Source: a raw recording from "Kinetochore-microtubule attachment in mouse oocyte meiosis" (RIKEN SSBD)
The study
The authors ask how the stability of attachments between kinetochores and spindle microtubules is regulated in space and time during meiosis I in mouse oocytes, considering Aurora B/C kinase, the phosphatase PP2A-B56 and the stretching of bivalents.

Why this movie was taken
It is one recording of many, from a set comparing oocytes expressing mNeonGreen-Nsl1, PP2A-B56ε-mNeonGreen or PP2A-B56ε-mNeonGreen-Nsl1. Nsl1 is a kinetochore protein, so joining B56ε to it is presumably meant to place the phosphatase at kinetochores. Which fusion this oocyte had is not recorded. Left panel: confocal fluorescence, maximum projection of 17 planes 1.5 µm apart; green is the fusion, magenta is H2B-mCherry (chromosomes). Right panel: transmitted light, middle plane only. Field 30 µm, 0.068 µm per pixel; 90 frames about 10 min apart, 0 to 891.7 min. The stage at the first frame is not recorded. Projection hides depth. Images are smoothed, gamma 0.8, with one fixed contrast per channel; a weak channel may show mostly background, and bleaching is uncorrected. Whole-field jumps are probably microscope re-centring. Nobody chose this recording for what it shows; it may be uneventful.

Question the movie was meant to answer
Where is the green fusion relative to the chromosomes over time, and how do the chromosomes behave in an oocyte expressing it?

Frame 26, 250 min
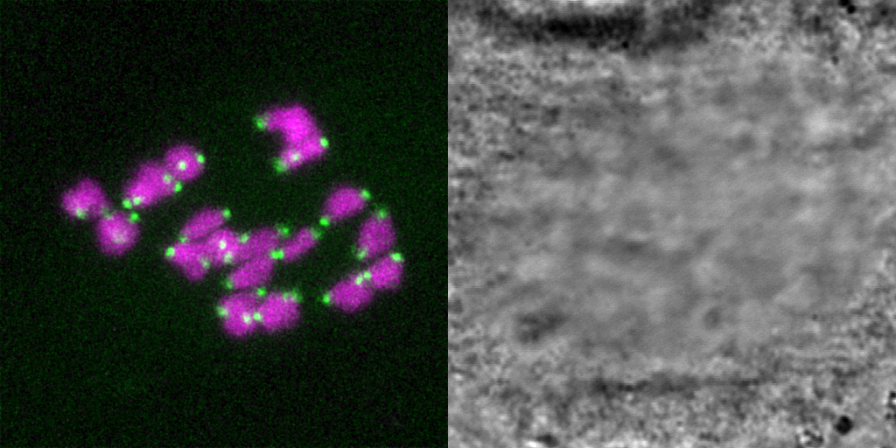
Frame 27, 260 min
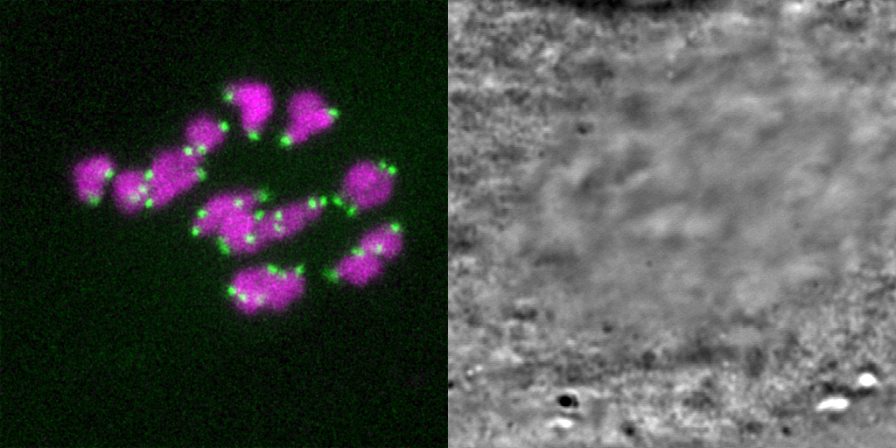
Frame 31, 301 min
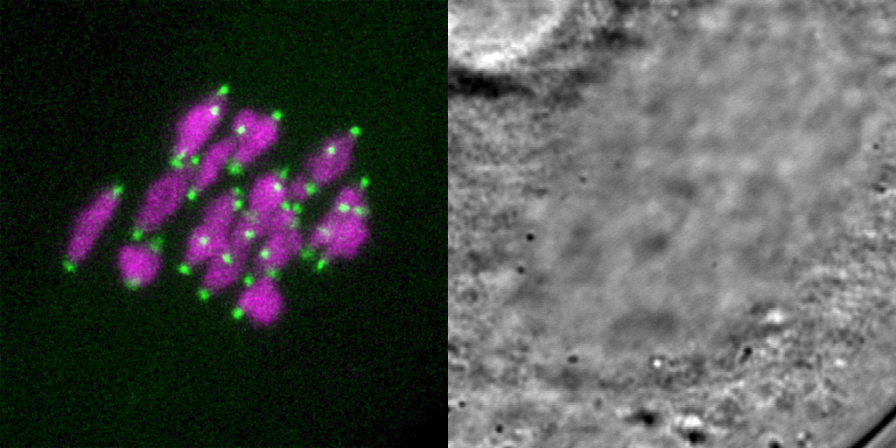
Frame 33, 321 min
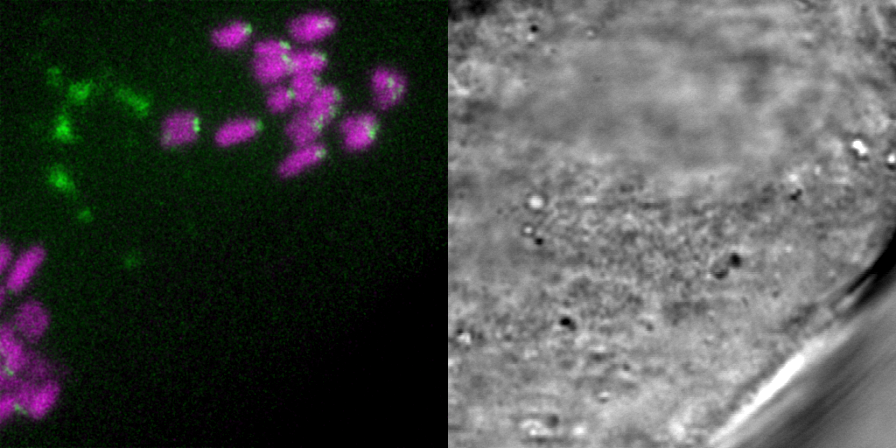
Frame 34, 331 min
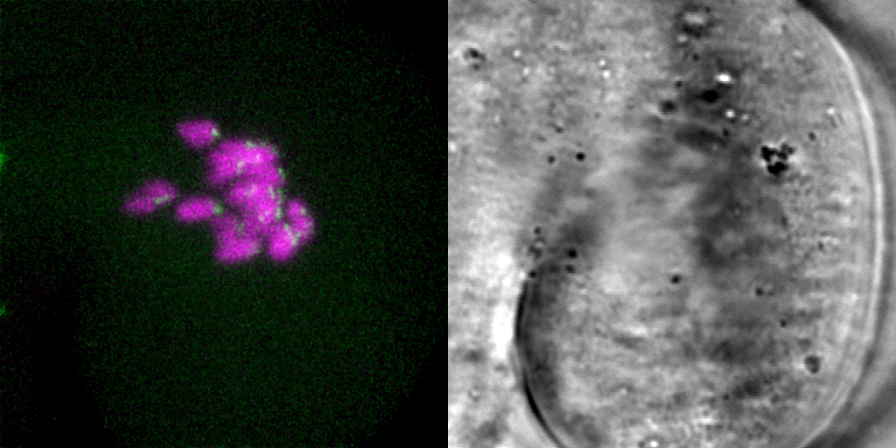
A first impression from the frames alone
Anaphase I begins from a staggered, strongly stretched array that never formed a metaphase plate. Frames: at 301 min most bivalents are parallel and elongated but spread about 13 µm along the pulling axis; two remain rounded, the lowest with foci on one side. By 321 min the homologue sets are at least 20 µm apart. Established: normal mouse oocytes usually align before anaphase, and their checkpoint is relatively permissive. Inference: stable end-on attachment and tension may have satisfied the checkpoint without congression, as could happen with excess kinetochore phosphatase; weakened signalling is the alternative. The construct is unrecorded.

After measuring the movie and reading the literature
Egg chromosomes split before lining up fully
In one of the three mouse eggs seen to divide, the paired chromosomes separated early, while still scattered along the direction of pull instead of gathered in one row at the middle.

The decisive tests cannot be run here: the construct is unrecorded, the z-stack is not supplied, and neither microtubules nor checkpoint proteins are imaged. What follows is one oocyte of three that divided.

A mouse oocyte normally spends late meiosis I gathering its bivalents at the spindle equator before homologues part. In L12 that was not completed. At 280-301 min the bivalents are mostly elongated and parallel but staggered along the pulling axis; at 311 min homologues are separating (intensity peaks 24 to 32), and at 321 min there are two distant sets.

One frame before anaphase, pair midpoints have SD 4.6 µm in L12 (11 pairs), 3.0 in L5 and 0.55 in L6. Mass along the axis gives about 4.0, 2.9 and 2.0 µm, in the same order at every threshold and angle tried. L12 differs clearly from L6 but only by degree from L5: the permutation test is borderline (p = 0.055), outline aspect ratios are equal (0.76 and 0.75), and a two-cluster score runs the other way. Projection is an unlikely cause, since a plate tilted enough to look like this would foreshorten the bivalents, and they are not shorter than in L5. Stretching is unexceptional, and one-sided attachment of the round bivalents is not shown.

Timing is more informative. From nuclear breakdown, anaphase came at about 290 min in L12, 400 in L5 and 490-500 in L6. At about 285 min L5 was as spread as L12, then compacted over a further 100 min. So compared with L5, L12 lacked the final wait and not the ability to congress. L6 may have aligned sooner, but that value depends on the axis chosen. L10 stayed scattered with no anaphase in its record.

The economical reading is early anaphase in a cell whose checkpoint depends weakly on chromosome position. The nearest opened paper, PMC4614028, shows early, misaligned anaphase after Zwint-1 loss. PMC3898714 states that rare misaligned bivalents do not block meiosis I, and PMC12214816 links MPS1 inhibition to early anaphase and to misalignment. What remains new is only the extent of stagger in this oocyte.

The first reader's cause, excess kinetochore phosphatase, is compatible with a review's account of the source paper but untested. Weak checkpoint signalling and ordinary variation fit too. The source paper was not readable and may already plot this. The useful step is to unblind the constructs and plot axial spread against time since nuclear breakdown for every oocyte.

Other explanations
These overlap and are not exclusive.
1. Excess kinetochore PP2A-B56 stabilised attachments and silenced the checkpoint (about 15-20% as specific cause). For: a B56-Nsl1 fusion is in the set; a review says recruiting more PP2A-B56 changes attachment timing without changing stretching. Against: construct unknown; L10, which like L12 has small faint prophase foci, did not divide (the grouping is a guess). Untested.
2. Weak checkpoint without stable attachment (about 15%). For: early anaphase resembles Zwint-1 knockdown and MPS1 inhibition. Against: most bivalents lie stretched between opposed foci and most homologues part by frame 33. Untested.
3. Ordinary variation between oocytes or handling effects (about 35%). For: L5 is intermediate and the L12-L5 difference is borderline. Not excluded with 3 divisions.
4. Projection of a tilted compact plate (about 5%). Against: a 13 µm spread from a plate about 15 µm wide needs about 60° of tilt, which would halve projected lengths; they are not shorter than in L5. The z-stack is unavailable.
5. A plate formed and was lost between 10-min frames (about 3%). Against: frame 31 is scattered and frame 32 is separating.

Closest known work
Nearest opened: PMC4614028 (passages). Zwint-1 knockdown oocytes extrude the polar body about 1 h early with misaligned homologues. Same: early, misaligned anaphase I. Differs: perturbation, and lagging chromosomes.
PMC3898714 (passages): meiosis I is unaffected by rare misaligned bivalents. Its references include the 2012 study titled 'Timing of APC activation... predicted by microtubule-kinetochore attachment but not by bivalent alignment or tension' and Gui & Homer 2012, 'Spindle assembly checkpoint signalling is uncoupled from chromosomal position in mouse oocytes'; searches 25 and 26 found neither, so they are known here by title only. Differs: a few bivalents, not a whole staggered array.
PMC7072534 (opened): review; checkpoint satisfied by early attachments. Same principle.
PMC12214816 (passages): MPS1 inhibition or MAD2 removal accelerates anaphase; MPS1 inhibition increases misalignment. Differs in perturbation.
PMC3220673 (passages): argues for a robust checkpoint, the contrary view.
PMC3816256 (passages): Sgol2-PP2A helps silence the checkpoint.
Left as new: only the extent of the stagger in one oocyte of this dataset; no new principle.

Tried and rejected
Two-cluster score of green foci as a plate test: weakly discriminating and, between L12 and L5, against my reading (0.72 vs 0.65). Outline aspect ratio: does not separate L12 from L5. Permutation test on pair midpoints: borderline, p = 0.055. Looking only at the last frame before anaphase: misleading, because at matched age L5 is equally spread. Reading the construct from green signal: prophase patterns split L5/L6 from L10/L12 but cannot name a construct, and contrast is set per movie. Duplicate-frame check: none.

